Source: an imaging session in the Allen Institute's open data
# Rewarded for silence, motor cortex falls quiet after the reward

In most brain-computer interface experiments, an animal earns a reward by making a chosen neuron fire more. In this session the rule ran the other way, and it applied to a crowd. A water spout moved toward the mouse whenever the pooled signal of 239 cells in its motor cortex went down.

The mouse was rewarded on 98 of 130 trials, which looks like control. Yet the circuit did nearly the opposite of what was asked. It greeted the start of a trial with a burst of activity, and it reached its deepest quiet just after the water had arrived, when quiet earned nothing. The session shows what a patch of motor cortex does as a whole around a cue, a lick and a drink, with no clear sign that 25 minutes of an opposing reward rule taught it otherwise.

## The circuit and the task

The cells lay 125 µm deep in primary motor cortex, at the top of layer 2/3, in a ten-month-old female mouse. Excitatory neurons in this layer combine input from sensory cortex, thalamus and other frontal areas, and pass it to each other and to the deeper cells that send commands out of the cortex. Here they made the calcium indicator jGCaMP8s, which brightens when a neuron fires. A two-photon microscope imaged them about 19 times a second.

Each trial began with the spout withdrawing and, 0.2 s later, a tone sounding. The head-fixed mouse then had 10 s to bring the spout 6 mm closer, in about 12 steps, and a lick released the water. In the published version of this task a single neuron drives the spout by becoming more active, and mice improve within tens of trials (Daie and colleagues, 2026, preprint). This mouse's earlier training is not recorded with the session.

A "cell" below means the light from one outlined spot, which includes the surrounding mesh of axons and dendrites, the neuropil. Only 23 of the 239 had pronounced transients of their own. The "population signal" is the average of all the spots, and is best read as the bulk activity of the local excitatory tissue. Percentages are changes in its brightness, or in a cell's. Bursts are measured from the level just before them.

## 1. The spout answered to the whole population going quiet

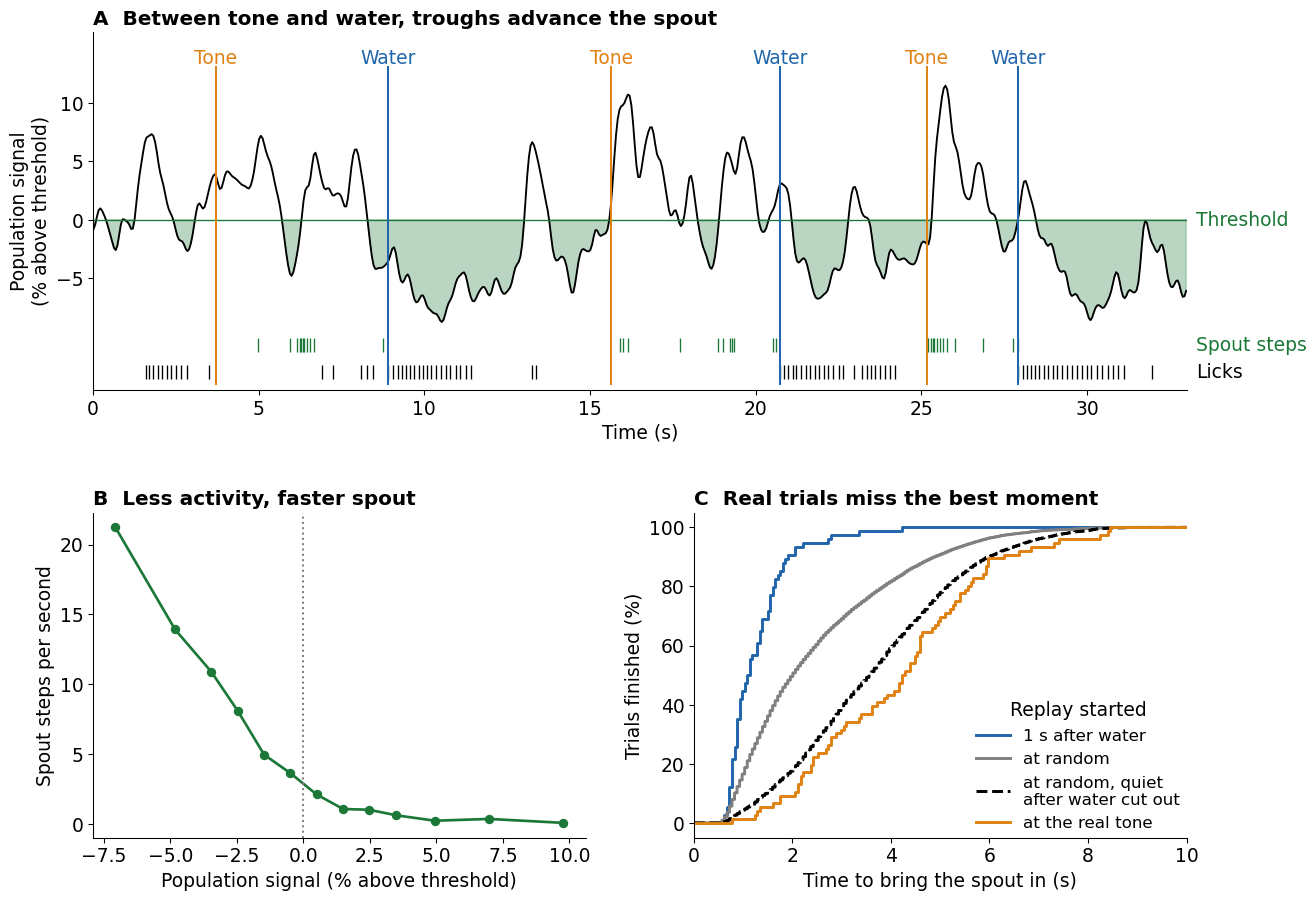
The troughs between population bursts advanced the spout (panel A). It took about 14 steps a second when the population was 5% below a threshold, and fewer than half a step a second when it was 5% above (panel B). The command trailed the cells by nearly half a second.

This rule is inferred from the recording, but after an erratic first minute the evidence is strong. Given one moment with the command on and one with it off, the population was dimmer in the first 94–95% of the time, where chance is 50%. The best single cell managed 77–78%. Giving each cell its own weight did no better on held-out data than counting all equally.

An average over so many cells washes out whatever each does privately and keeps what they share. One fluctuation, with the same sign in 236 of the 239, carried 16% of their variance, six times as much as the next largest pattern. To move the spout, the mouse therefore had to influence something common to the field, most plausibly its shared input.

## 2. The circuit was busiest when quiet would have paid

Performance was steady in two stretches, minutes 4–11 and 14–22, in which the mouse succeeded on 72 of 74 trials. The population spent 66% of those stretches below threshold. While a trial was open it was below threshold only 37% of the time, and in the first second after the tone only 22%. From 1 to 3 s after the water, the figure was 93%. The task itself creates up to half of this contrast, because quiet ends a trial and activity starts the next. A random signal with the same rhythm and range gave 49% during trials and 73% after water.

Replaying the recorded activity through the spout's rule shows the cost (panel C above). Started at the real tones, the replay tracked the real trial durations closely (rank correlation 0.92) and took a median of 4.3 s, against an actual 3.8 s. Started one second after a reward it took 1.1 s, and at random moments 2.0 s. Random starts owed most of their advantage to the quiet after water. With that cut out they took 3.6 s.

The mouse may still have had some control, by holding the overall level down. But at these thresholds success needed no well-timed quiet: the random signal also fetched the spout on nearly every trial.

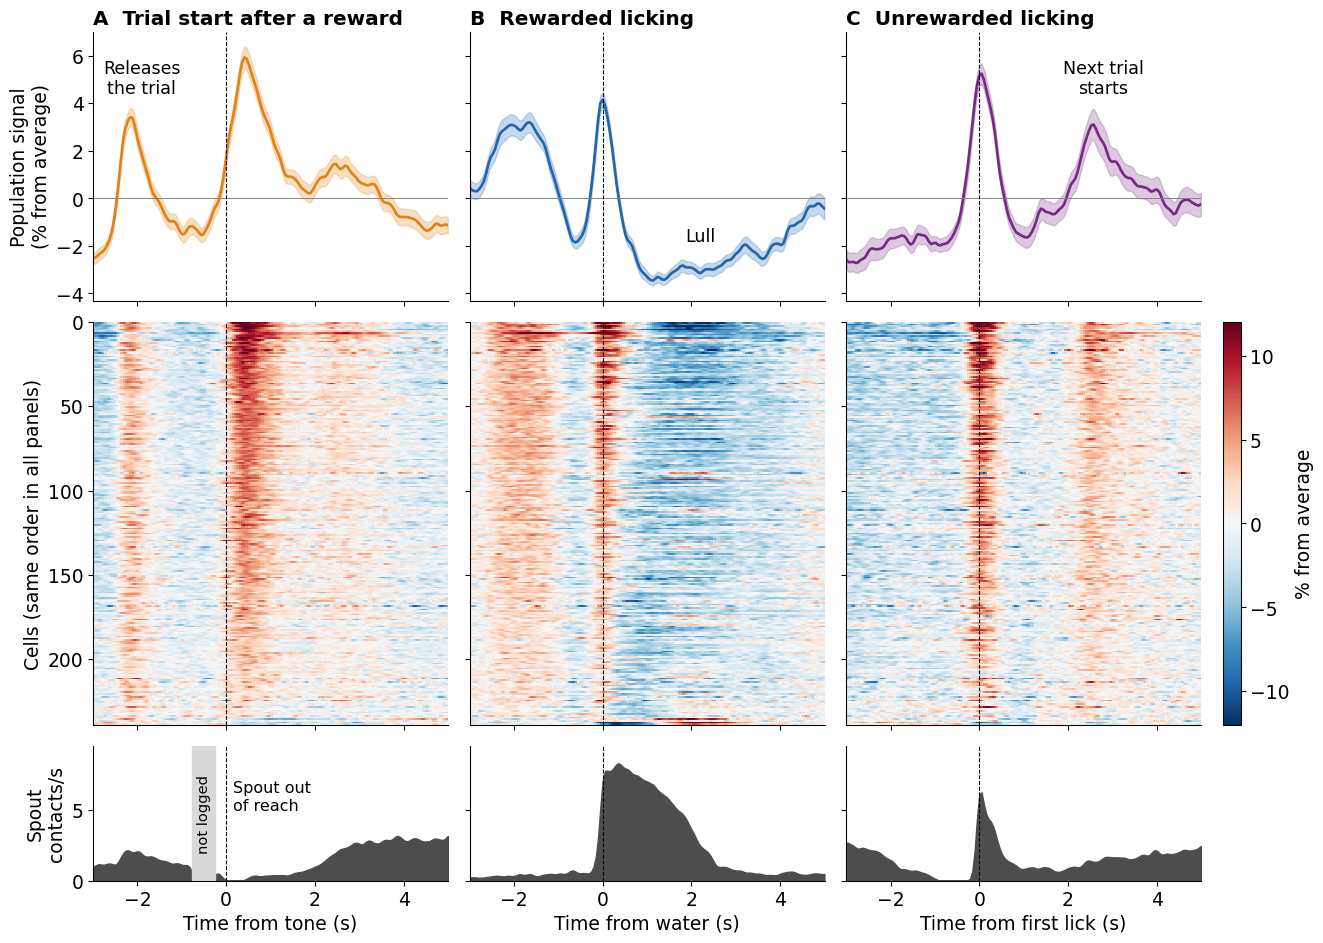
The most conspicuous obstacle was an opening burst (panel A; the rows of the coloured maps are cells, ordered by the size of this burst). On trials following a reward, the population was already climbing as the spout withdrew. It had risen by 7.2% at its peak, 0.4 s after the tone, and had fallen halfway back by 1.1 s. Of the 239 cells, 215 rose more than expected from randomly shifted trial times, and none fell. At least two-thirds of the burst remained after allowing for measured brain motion.

Responses to the start cue are common in this task. Daie and colleagues deliberately avoided strongly responsive cells, because under the usual rule such cells would earn water without learning. Under the reversed rule the same response is a handicap. Its slow rise and a small accompanying shift of the brain suggest a body movement, such as whisking, bracing or licking, which goes undetected once the spout is out of reach. If the mouse had previously been rewarded for raising activity, it could also be an old habit. Both ideas are guesses, since the body was not filmed.

## 3. The population marks the start of licking, then drops out

The mouse made 68 short, unrewarded bouts of licking, typically of three licks and mostly some seconds after a drink. These show what the circuit does just before a self-timed act (panel C above). The population stayed flat until about 0.6 s before the tongue touched, with no slow ramp. It reached a fifth of its 6.8% rise about 0.4 s before contact and peaked around contact. In all, 188 cells took part. The burst thus leads the touch, although the clocks agree only to about 0.1 s and the jaw must open before the tongue lands. This looks like activity tied to the launch of a movement, with no sign of lengthy preparation in the bulk signal.

Rewarded licking began with a similar burst of 5.8%, rising from the trough that had brought the spout in (panel B). It peaked as the water was released, too early to be a response to it. It had lost half its height by 0.3 s, while the tongue was still going at seven to eight licks a second.

Then came a lull. From 1 to 3 s after the water, the population sat 3.2% below its running average, and 204 cells were significantly dimmer than usual. Bursts came at 0.14 a second, compared with 0.42 during open trials. The lull outlasted the roughly 2 s of drinking and wore off by about 6 s. Its floor lay only a little below the ordinary troughs within trials, so much of it was simply an absence of bursts. Ten cells brightened instead, but no more than three did so convincingly once motion-related patterns were set aside.

A plausible mechanism is that this cortex is driven when an action begins, and loses that drive once brainstem circuits are sustaining the lick rhythm and the rest of the body is still. Local inhibition could contribute. In whisker motor cortex, about two-thirds of layer 2/3 neurons are suppressed during ongoing whisking (Sreenivasan and colleagues, 2016), so upper layers need not stay active while a rhythmic movement continues.

The lull is less securely neural than the opening burst. Drinking displaced the brain by about 1.4 µm. The relation between motion and brightness at other times predicts at most about half of the dimming, but fitted with the drinking periods included, motion can absorb up to 85%. Against a pure motion artefact, the population was still over 2% down at 3–4 s, when licking had nearly stopped and the average displacement was small. Blood is another candidate. Changes in vessels alter two-photon brightness by around 1% even with a fluorescent protein that does not sense calcium (Yogesh and colleagues, 2025).

## 4. The burst at an unrewarded lick often released the next trial

After a reward, the apparatus would not begin a new trial until the spout command had been off for half a second. Under the reversed rule, that meant waiting for the population to become active. The lull therefore held up the task. The next tone could have come 4.2 s after the water, but came after a median of 7.1 s.

This explains the peak 2 s before the tone in the figure above. The apparatus waited for that burst, so it is no evidence that the cells anticipated the trial. In 31 of 87 delayed starts, the releasing burst coincided with the beginning of an unrewarded lick bout. Shuffled waiting times gave about 7 such coincidences (95% range 3–12). The share fell from half of the delayed starts in the first 11 minutes to under a quarter afterwards, as these licks became rarer.

The result was a loop that could run without any insight on the mouse's part. The cortex quieted during drinking and stirred with a further lick or other event, the trial opened, and the following troughs brought more water. The mouse may have learned that an extra lick restarts the task, but merely checking for leftover water would have had the same effect.

## 5. The opening burst is missing after failures, and fades

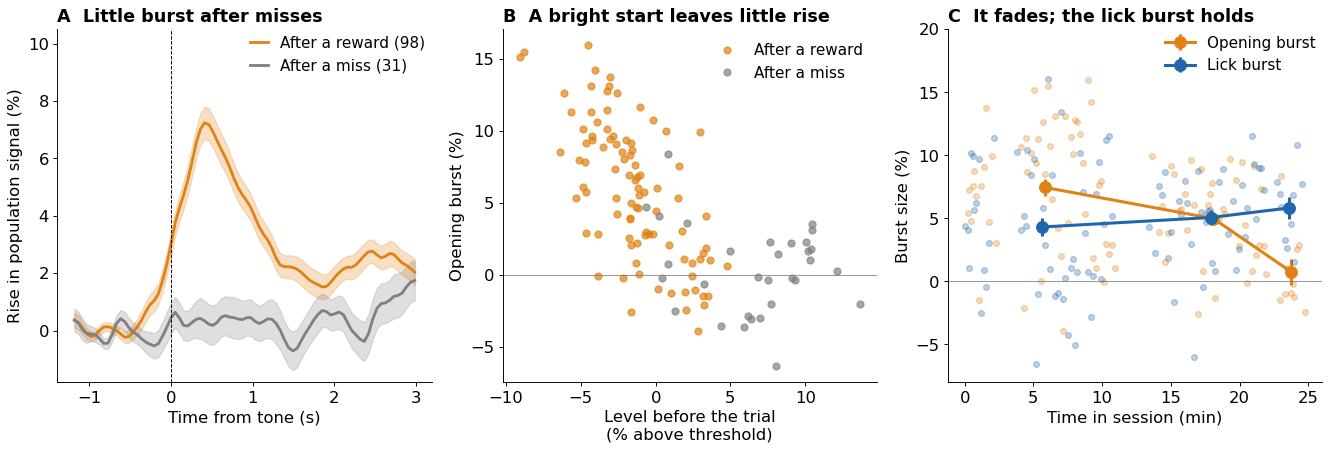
Averaged over most of the first second after the tone, the population rose 5.9 ± 0.5% after a rewarded trial and 0.4 ± 0.5% after a miss (panel A; means and standard errors). The burst is therefore no fixed response to sound.

It need not reflect the reward itself, however. The population was already above threshold before 30 of the 31 trials that followed a miss, but before only about a quarter of those that followed a reward. When it started 0–5% above threshold it rose little either way, by 1.7% after 26 rewards and 1.3% after nine misses (panel B).

After a miss the spout also has less far to withdraw, although after eight misses in which it had come at least halfway, the burst was still only 1.0%. One accident of the session is suggestive. Through thirteen consecutive trials that followed misses, the response never exceeded about 3%. The mouse then received water without any neurally driven steps, presumably because the experimenter moved the spout. At the very next tone the population rose 10.6%. Recent water, a full withdrawal from the mouth and a quieter starting point cannot be separated here.

Even after rewards, the burst shrank over the session (panel C). It averaged 7.6% in the first 11 minutes, 5.0% in minutes 14–22 and about 1% in ten trials of the last three minutes. The burst at the first rewarded lick held at 4–6%. Bleaching or a failing image would have reduced both.

Losing a counterproductive burst is just what learning should produce, but the other evidence does not support that reading. Trials with smaller bursts were no faster (rank correlation 0.08), so the opening burst alone did not set the pace. Trials grew slower through the first steady stretch and faster through the second (correlations with time of +0.44 and −0.38). Meanwhile the mouse took fewer licks per reward, 17 early and 10 late, and its delay in licking an arrived spout doubled from 0.10 to 0.21 s. Waning motivation or habituation is the simpler explanation, although some learning cannot be excluded.

## 6. Runs of failure bring out the same few cells

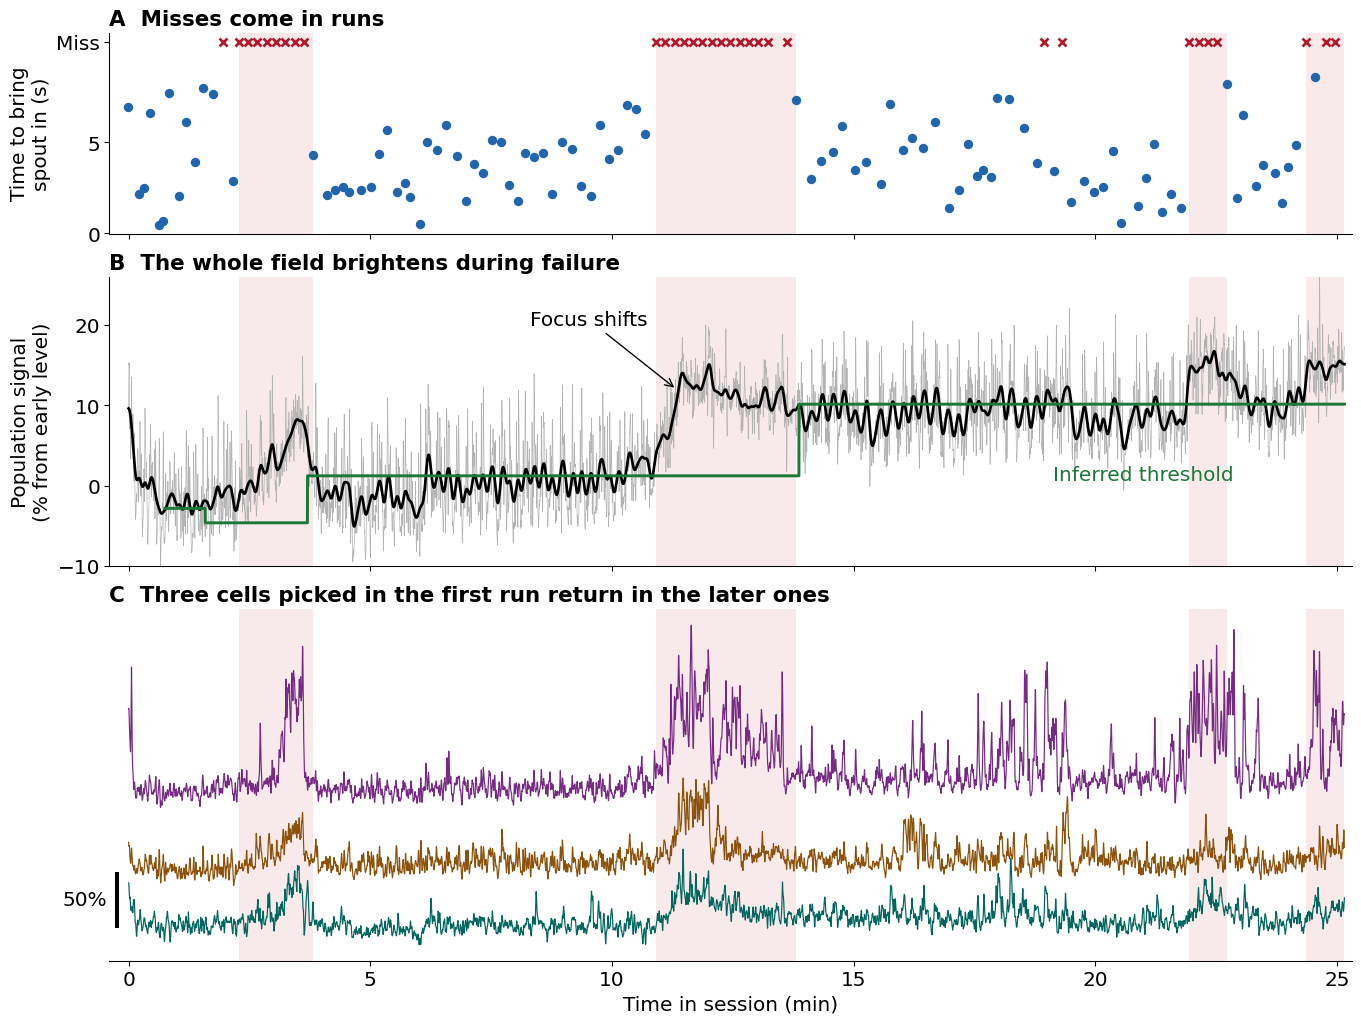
Of the 32 unrewarded trials, 29 fell in four runs (shaded), the last cut short by the session's end. One might expect an idle mouse to have a quieter motor cortex, and so to succeed by default. Once each run was established, the field was instead 6.9%, 2.5%, 5.3% and 4.4% brighter than in nearby successful periods. Some brightening is guaranteed, since brightness causes a miss and a miss brings no lull. Compared with open trials alone, the second run was no brighter and the others 3–5% brighter. In those, the floor between bursts rose as much as the average, while bursts kept about their usual rate. Steady firing could do this, but so could a slow change in blood volume.

A few cells changed far more than the rest (panel C). One brightened by 53%, 41%, 51% and 32%, and was the most strongly raised of all 239 in every run. It came on in rapid surges that brain position did not explain. Two others rose by 8–26%. The ten cells most raised in the first run rose by 9–12% on average in the three later runs, when the typical cell rose by 3–5%. The leading three supplied most of that excess; the other seven rose by about 5–6%. How much a cell brightened during failure was unrelated to its share in the opening burst (rank correlation −0.04).

The light of these cells did not cause the failures. Leaving all ten out barely changed the population's rise. In the first run, the leading cell became persistently active only about 50 s after the last reward, several misses in. It also fired during some successful trials later in the session. These cells may report an idle or unrewarded state, or a posture that goes with it. Mice are known to drift between engaged and disengaged states that last minutes and track arousal (Hulsey and colleagues, 2024). Without a view of the pupil or body, that identification is a guess.

The apparatus shaped the first two runs. The inferred threshold tightened by about 2% shortly before the first. Early in the second, the focal plane shifted, and the field stayed about 9% brighter for the rest of the session; the 2.5% above is measured against the new level. Both runs ended as the threshold was relaxed by about 6% and 9%, presumably by the experimenter, so those recoveries cannot be credited to the mouse. The last two runs came with no comparable change of threshold or focus, and they recruited the same cells.

## 7. The bursts share one pattern, with little internal order

Cells that rose most at the start of a trial also rose most at the start of unrewarded licking (correlation across cells 0.76), and dimmed most in the lull (−0.60). Three quite different moments thus looked largely like one pattern turned up or down. The same cells followed the shared signal most strongly at other times too (0.83), so the pattern may mainly reflect how much neuropil each spot takes in.

At first sight the opening burst also travelled through the cells in sequence. Among 187 strong responders, the earliest and latest fifths differed by 0.11 s in held-out trials, and the order repeated between alternate trials with a correlation of 0.50. Most of this vanished when two patterns linked to sideways brain movement were removed. The gap fell below 0.05 s and the correlation to 0.22. At this resolution the cells rose almost together.

A common input spreading through densely interwoven axons and dendrites would produce this result. It does not mean that nine in ten neurons spike at each tone. Sparse, ordered firing of individual cell bodies could lie hidden beneath the shared glow.

## What this session suggests

In this one mouse, the bulk signal of upper motor cortex rose when a trial or a lick bout began, subsided during drinking, and settled at a higher floor in most long spells without success. The interface rewarded the gaps in this pattern, with no clear sign that the pattern was reshaped to suit it.

One possible reason is that the rule sets the circuit against its own habits. If trying means moving, and moving drives the whole field, then effort postpones the reward. Whether a mouse can learn over days to bring on the quiet of drinking before the water comes is a question this session leaves open.

